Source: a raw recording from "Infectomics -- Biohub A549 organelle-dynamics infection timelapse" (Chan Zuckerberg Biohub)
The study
Live A549 human lung adenocarcinoma cells carrying fluorescent reporters were filmed on Mantis, a correlative label-free and light-sheet microscope, under three conditions: uninfected (well B2), dengue virus at MOI 5 (B3) and Zika virus at MOI 5 (B4), with 81 fields per condition for this marker set.

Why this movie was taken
It is one field of the Zika well, part of a systematic collection for comparing cells across conditions; it was not chosen for what it shows and may be uneventful. Left panel: fluorescence, green = CAAX-mScarlet (plasma membrane), magenta = H2B-IFP (nucleus). Right panel: label-free phase of the same field, one plane. No channel reports which cells are infected. 11 frames, 120 min apart, 5 to 25 h after infection (taking the archive's 'hours post perturbation' as the first frame); 0.260 µm per pixel. Fluorescence is a projection that may not span the full cell depth, with gamma 0.7 and fixed contrast; the brightest parts can saturate. Bleaching, drift and focus are uncorrected. Fields of one well can overlap, so they are not independent replicates.

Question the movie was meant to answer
What, if anything, changes in cell shape, membranes, nuclei, division, survival or phase texture over this period in the Zika-exposed well?

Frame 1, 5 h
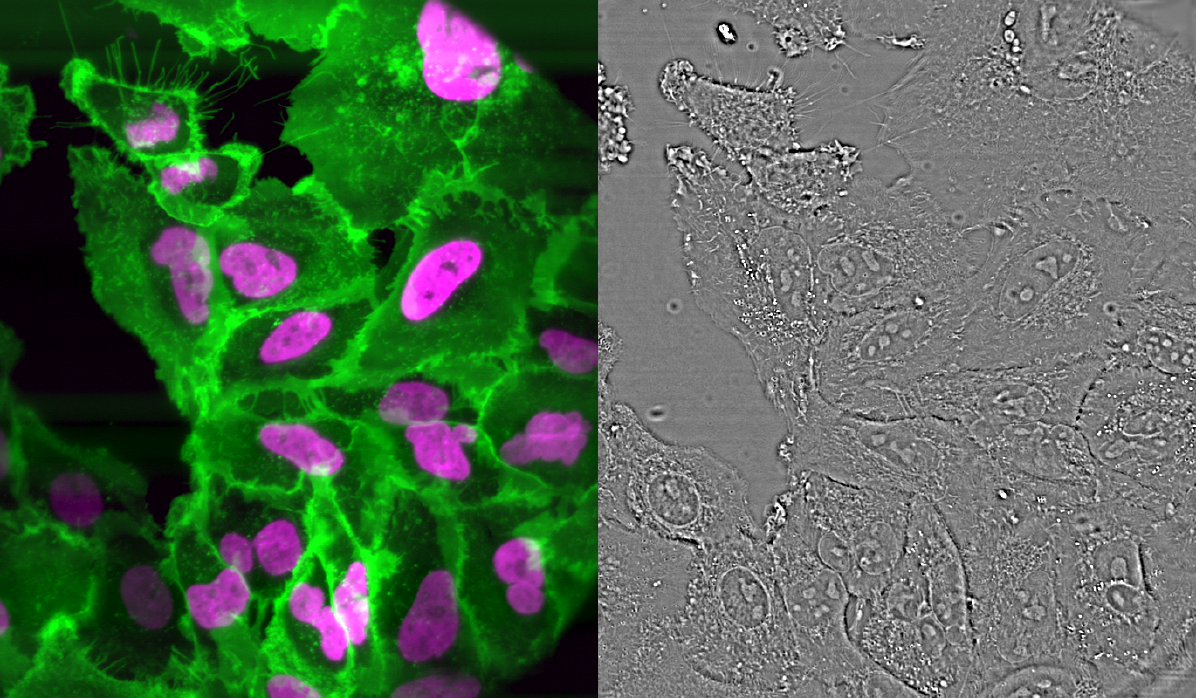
These are A549 cells, a lung adenocarcinoma line that grows as a flat, motile epithelial sheet. Prenylated CAAX-mScarlet marks the plasma membrane and some internal membranes, while H2B-IFP marks chromatin. In other work, Zika enters by endocytosis and replicates on remodelled ER beside the nucleus, with overt damage usually appearing a day or more after infection. The movie therefore probes the early-to-middle stage of exposure, and no marker here tells which cells are infected.

At 5 h most cells look viable and well spread. They press together along CAAX-rich borders and overlaps, and those facing the open gap extend thin, scalloped margins. Two small, compact cells at the gap are the exception: their phase texture is coarse, and one bristles with long, thin fibres, either filopodia or retraction fibres left as it pulled back. They may be stressed or simply poorly spread.

Most nuclei are in interphase, with nucleoli that exclude H2B and stand out in phase; I see no clear mitotic figure. Several nuclei are lobed or clustered, and one very large cell has a large, bright nucleus, perhaps polyploid. Such variation is common in A549, so it cannot be credited to virus. CAAX puncta and perinuclear phase granules likewise fit ordinary endosomes and organelles, making this the baseline.

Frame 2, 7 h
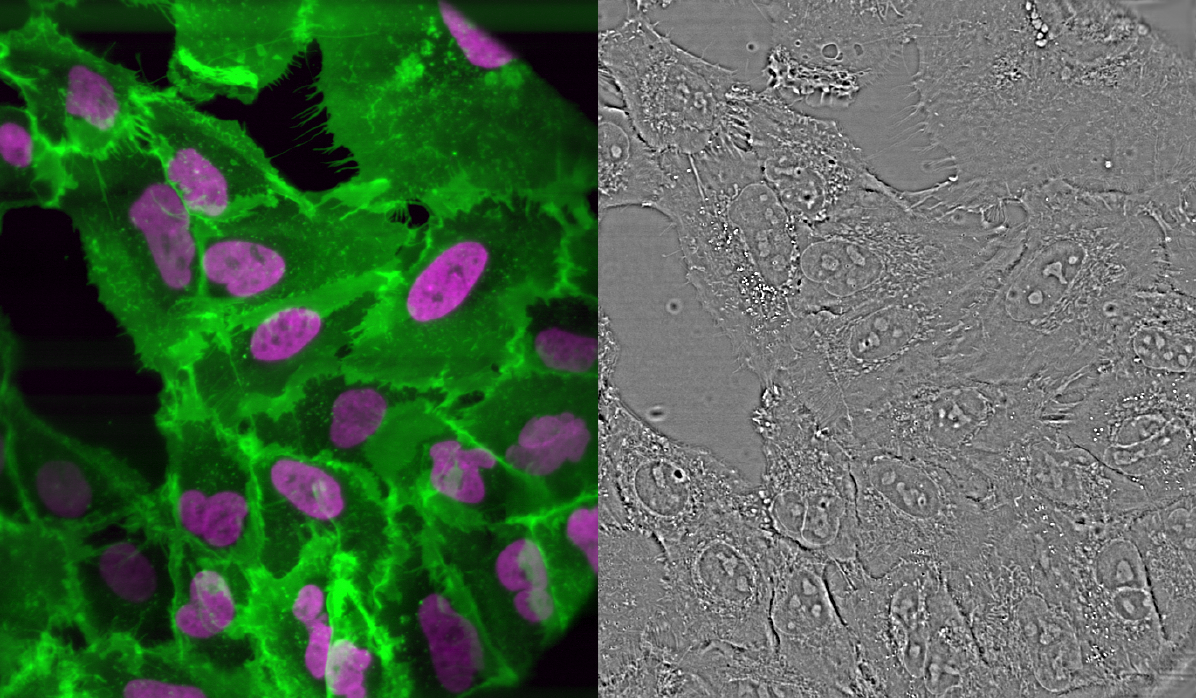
The two compact cells at the gap appear to have spread and joined the sheet, if I match them correctly across the 2 h step. Both now lie flat with smoother, oval nuclei and visible nucleoli, and one has moved outward to bridge the top of the open space to a neighbour. That argues against the earlier suggestion that they were stressed. They were probably still spreading, perhaps as sisters from a recent division, although the division itself was not seen.

The very large cell did the opposite: its margin and nucleus moved away from this spot, leaving parallel fibres across the newly bare strip, probably retraction fibres still attached to the substrate. Elsewhere, broad lamellae overlap neighbours and nuclei regroup, as expected in a motile sheet.

I see no mitotic figure, dying cell or distinctive new phase texture. Many nuclei have dimmer H2B, but bleaching or focus could explain that. Nothing here points to Zika.

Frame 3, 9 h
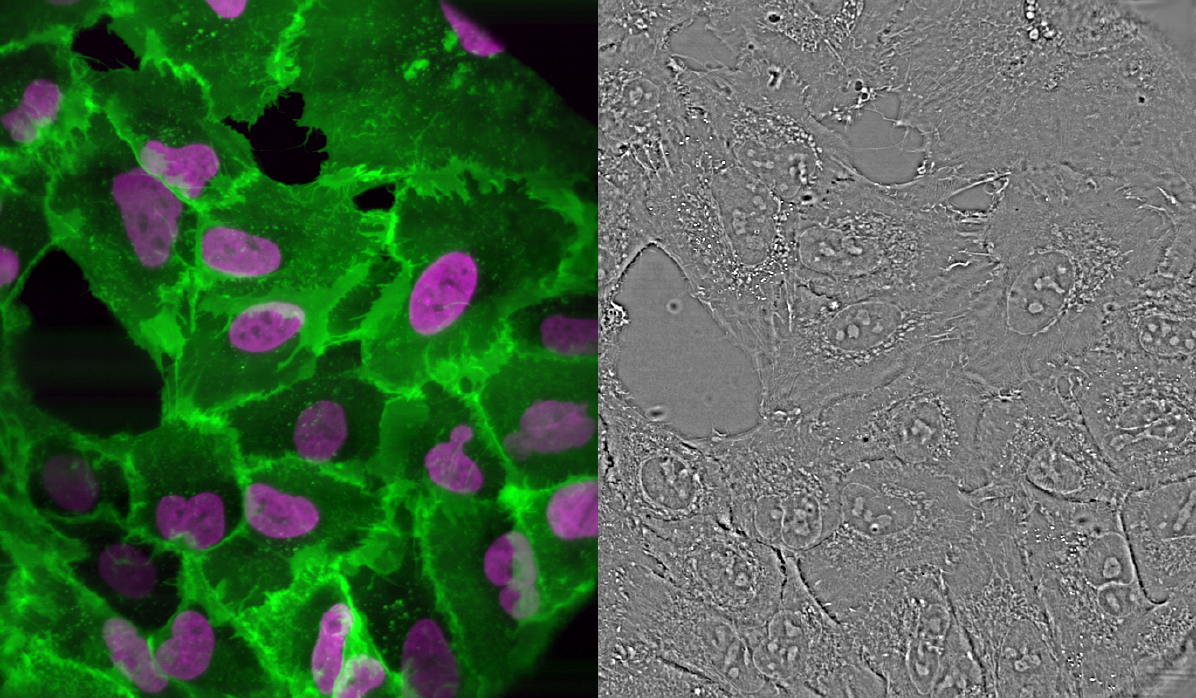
The sheet is closing its open spaces, as healthy, motile epithelial cells do when they find free substrate. Cells entering from the side now enclose the large gap, which previously ran to the field edge, and the bare strip above the central cluster has filled apart from small holes. The very large cell and its neighbours advance into the upper gap, so the large cell's earlier retreat was local and temporary. This was probably actin-driven spreading without local division, since I see no mitotic figure. Below, neighbours meet along straighter, more continuous CAAX borders, suggesting contacts are settling as crowding rises.

Nuclei deform with this movement. One that was oval at 7 h is now bent and lobed against a neighbour's border, and squeezing is a likely cause. A lower nucleus has carried a side lobe since 5 h and now holds it out as a knob on a narrow neck, so only the neck is new. I cannot exclude a virus effect, but a lobe already present at 5 h is more likely a standing irregularity of this nucleus. CAAX-rich caps over some nuclei could be overlapping lamellae or perinuclear membrane, so they are not evidence of Zika replication sites. No cell visibly dies.

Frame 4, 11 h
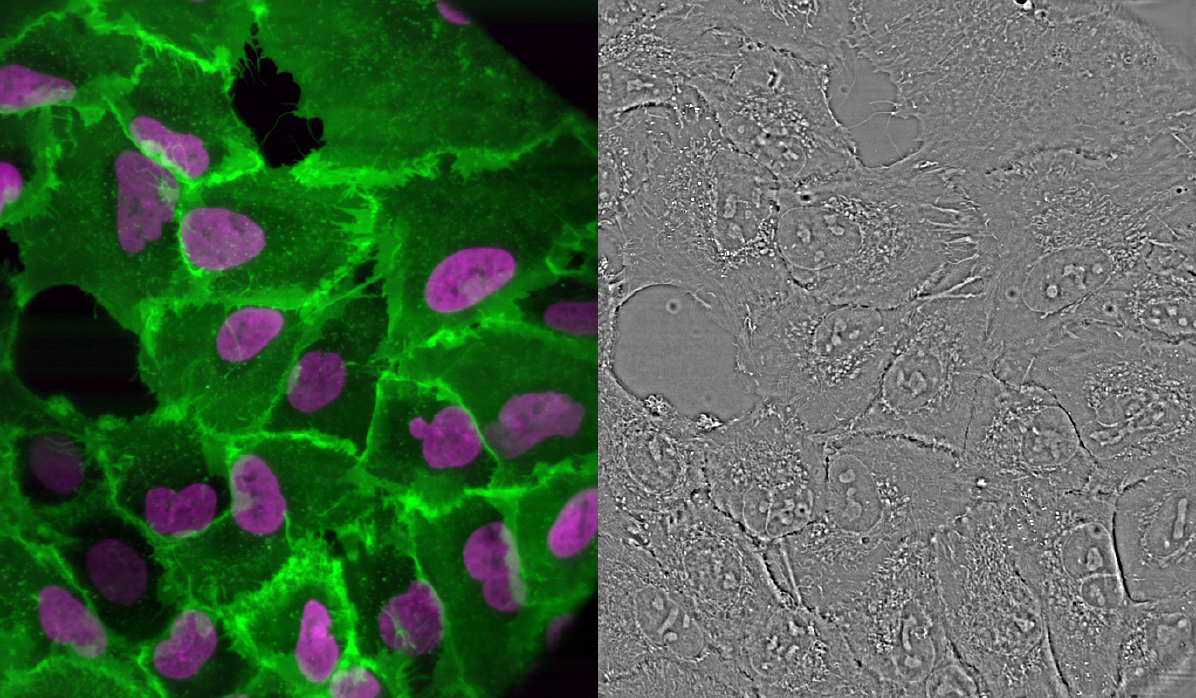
The sheet keeps rearranging by migration and mutual overlap rather than by division. A weakly H2B-labelled cell below the centre advances into the narrow space between its upper neighbours. The two small upper holes close and the large left gap shrinks and rounds, while the upper gap reopens as a ragged tail crossed by thin fibres, probably where lamellae pulled apart. Closure is therefore local and reversible. At the junction beside the central cells, spiky CAAX margins and straight phase fibres suggest edges adhering and pulling under tension.

The CAAX caps over nuclei are not fixed: one has largely vanished, leaving a thin line, while others have appeared elsewhere. That favours overlapping lamellae or folds over stable perinuclear membrane. The bent upper nucleus has smoothed, supporting squeezing, but the bulged nucleus keeps a narrow-necked knob, so its deformation lasts longer.

New granular clumps at the left gap's lower edge may be debris or ruffled margin. I see no mitotic figure or clear death, and nothing specific to Zika.

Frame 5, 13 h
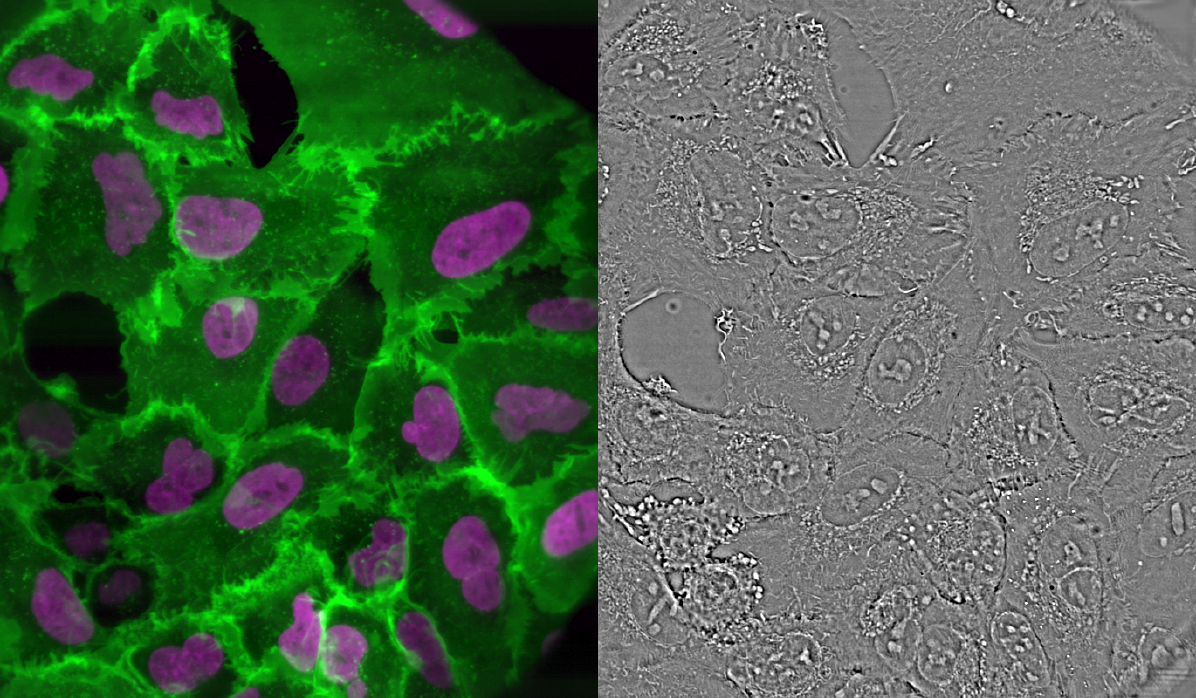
The sheet has probably gained its first division of the movie, though mitosis itself fell between frames. Where one flat cell with a broad, weakly H2B-labelled nucleus lay at lower left, two small cells now sit side by side with smaller nuclei, equally dim. Both are compact, with coarse, beaded phase outlines and bare substrate beside them, as expected of daughters still respreading after mitotic rounding. Shrinkage of two stressed cells would look similar; respreading by the next frame would favour division.

Rearrangement continues elsewhere. Neighbours reshape the upper gap into a smooth-edged spindle and narrow the left gap, while a small hole opens at a junction on the right. Many borders are spikier, suggesting active protrusion and retraction. The knob persists on its nucleus, now more elongated, so it is a stable bleb rather than a momentary squeeze.

One cell at lower centre has a crumpled nucleus and coarse, bright phase granules or vacuoles. Zika can cause vacuolation in other cells, but stress or crowding could explain this one.

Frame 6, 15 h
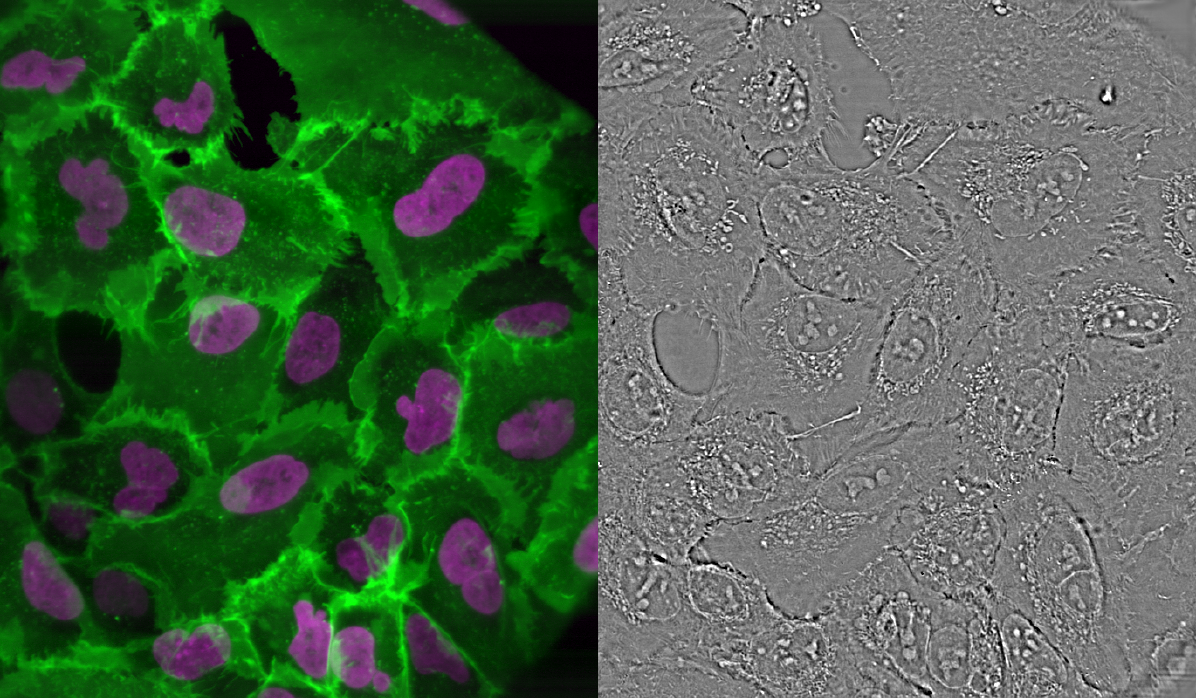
The two small, weakly H2B-labelled cells at lower left are flattening back into the sheet, which strengthens the case that they are daughters of a recent division rather than dying cells. Their beaded phase outlines have smoothed, the bare substrate beside them is mostly covered, and the lower nucleus is oval with visible nucleoli.

Elsewhere cells keep trading territory: neighbours narrow the left gap and seal the small hole at the right-hand junction, while a new hole opens beside the still-ragged upper gap. The cell with the knobbed nucleus pushes a broad, smooth-edged lamella across its left neighbour, probably by actin-driven spreading.

Several nuclei are more indented: the large upper-right one gains a waist, an upper-left one is more deeply lobed, and the knobbed nucleus keeps its bleb while gaining a notch. Migration and crowding could cause this, and a virus effect is untested. The suspected vacuoles at lower centre are less conspicuous, so they are not progressing. I see no clear death.

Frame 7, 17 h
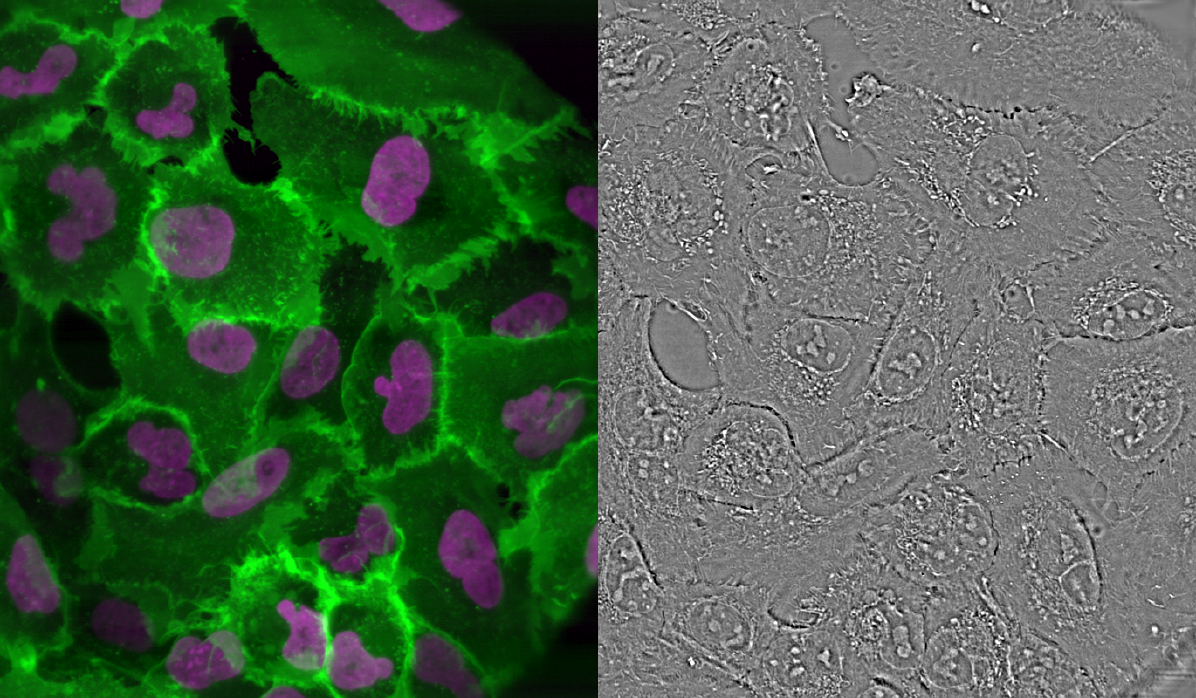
The sheet is still reshaping by migration, with neighbours gaining and losing ground at shared borders. The upper-right cell pushes toward the upper gap, leaving it a narrow channel crossed by a thin strand, and its nucleus moves the same way, becoming shorter and broader but keeping a notch. The small hole beside this gap shrinks to slivers. The central cell draws in its right margin and gains short, CAAX-rich streaks, probably dorsal ruffles or microvilli.

The CAAX cap over the nucleus below it fades while a sharp-edged one appears over the next nucleus, again favouring shifting overlaps. The two presumed daughters seem to be separating; the lower one is flat with clear nucleoli, which further supports division.

Nuclear shape remains unsettled: one right-hand nucleus, irregular at 11-13 h and rounder at 15 h, is deeply lobed again, so its shape comes and goes. The knob is different, having marked its nucleus in every frame since 5 h; it is a standing bleb rather than damage that builds up during exposure. Crowding could explain the fluctuating lobes, as could a virus effect. I see no mitotic figure or death.

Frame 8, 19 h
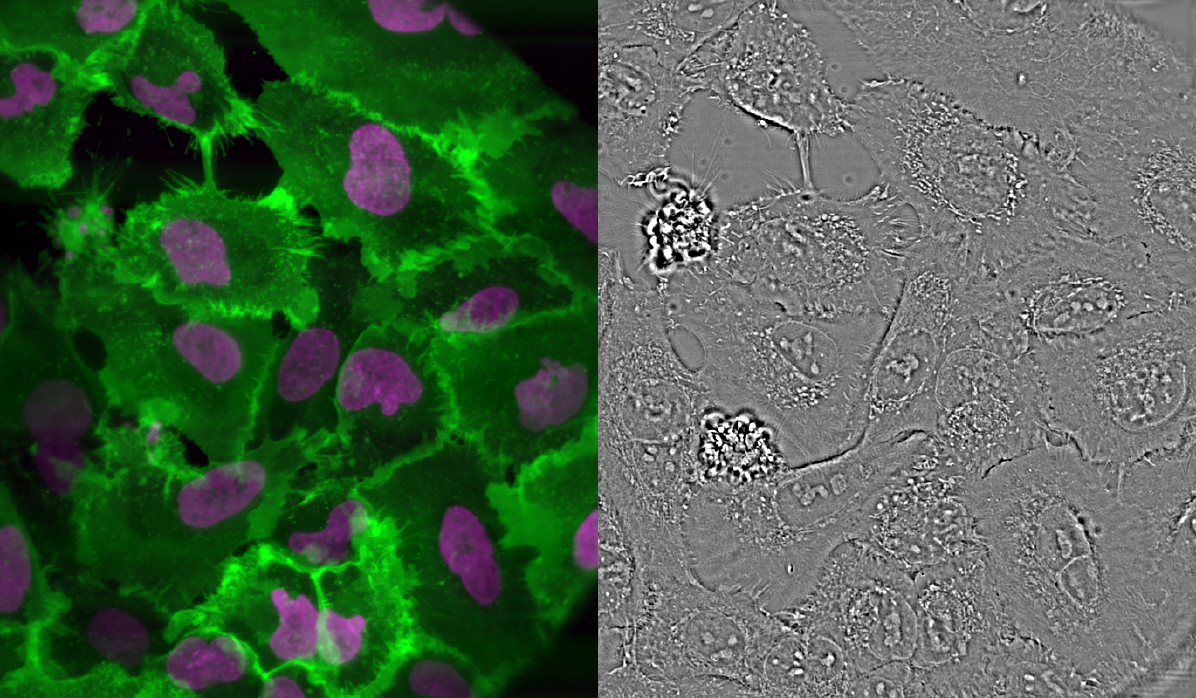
Two cells have died since 17 h, the first clear deaths in this movie. The flat cell with the C-shaped nucleus beside the central cell, and the one with the lobed nucleus at lower left, are each reduced to a tight, bubbly, high-contrast cluster in phase. Where their nuclei lay, only small H2B-positive pieces remain, so chromatin probably fragmented; some may lie above the imaged depth. Shrinkage, blebbing and nuclear fragmentation together suggest apoptosis, completed within 2 h.

The upper death leaves CAAX-rich retraction fibres and a wide gap, now joined to the old upper one. Its neighbours pull apart, linked by a stretched membrane tether, and the central cell contracts with a smaller nucleus. Neighbours instead cover most of the lower cell's territory, leaving small holes.

Both cells had indented nuclei beforehand, but similarly lobed cells survive, so lobing alone does not predict death. In other work Zika at low dose roughly doubled caspase-3/7 activity in A549 cells by four days, and more when the RNA sensor RIG-I was missing [PMC7349056]. Three uninfected fields from this experiment, two of them overlapping, show no comparable fresh remnant by this hour. That makes a virus link plausible, but neither cell's infection is known and so few fields cannot give a rate.

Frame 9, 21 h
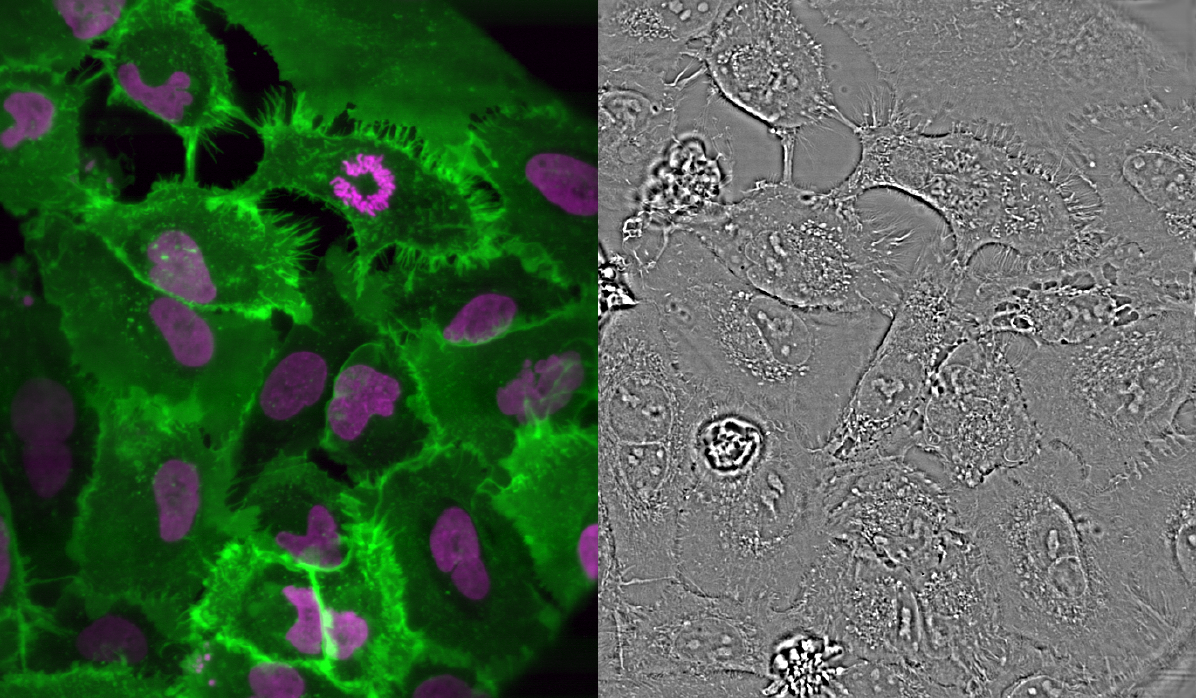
The upper-right cell has entered mitosis, the first caught directly in this movie. Its large interphase nucleus has become a ring of condensed, H2B-bright chromosomes, and its nuclear outline is gone in phase. This fits prometaphase seen roughly along the spindle axis, with chromosome arms pointing outward. The cell is drawing in from its neighbours, leaving dense CAAX-rich retraction fibres and opening a gap beside the central cell, but is not yet fully rounded. Its notched nucleus did not prevent mitotic entry.

Death also continues. At the bottom, a two-lobed nucleus that was intact at 19 h is replaced by small H2B fragments beside a bubbly phase cluster, much like the earlier apoptotic remains. A fourth such cluster, with an H2B-positive dot at its rim, has appeared at the left field edge; it is probably another death, though its cell lay mostly outside the view. The lower-left corpse has shrunk to a compact ball, and a neighbour has sealed the holes around it.

The right-hand lobed nucleus looks more broken up. The cell above it has acquired a chain of smooth, phase-dark compartments around its nucleus, the largest about 30 µm². CAAX signal continues across them and the cell's borders show no matching gaps, so they are probably vacuoles. Zika swells the ER into such vacuoles in HeLa cells, fibroblasts and astrocytes [PMC9555206], but nothing here shows that this cell is infected or what the compartments are.

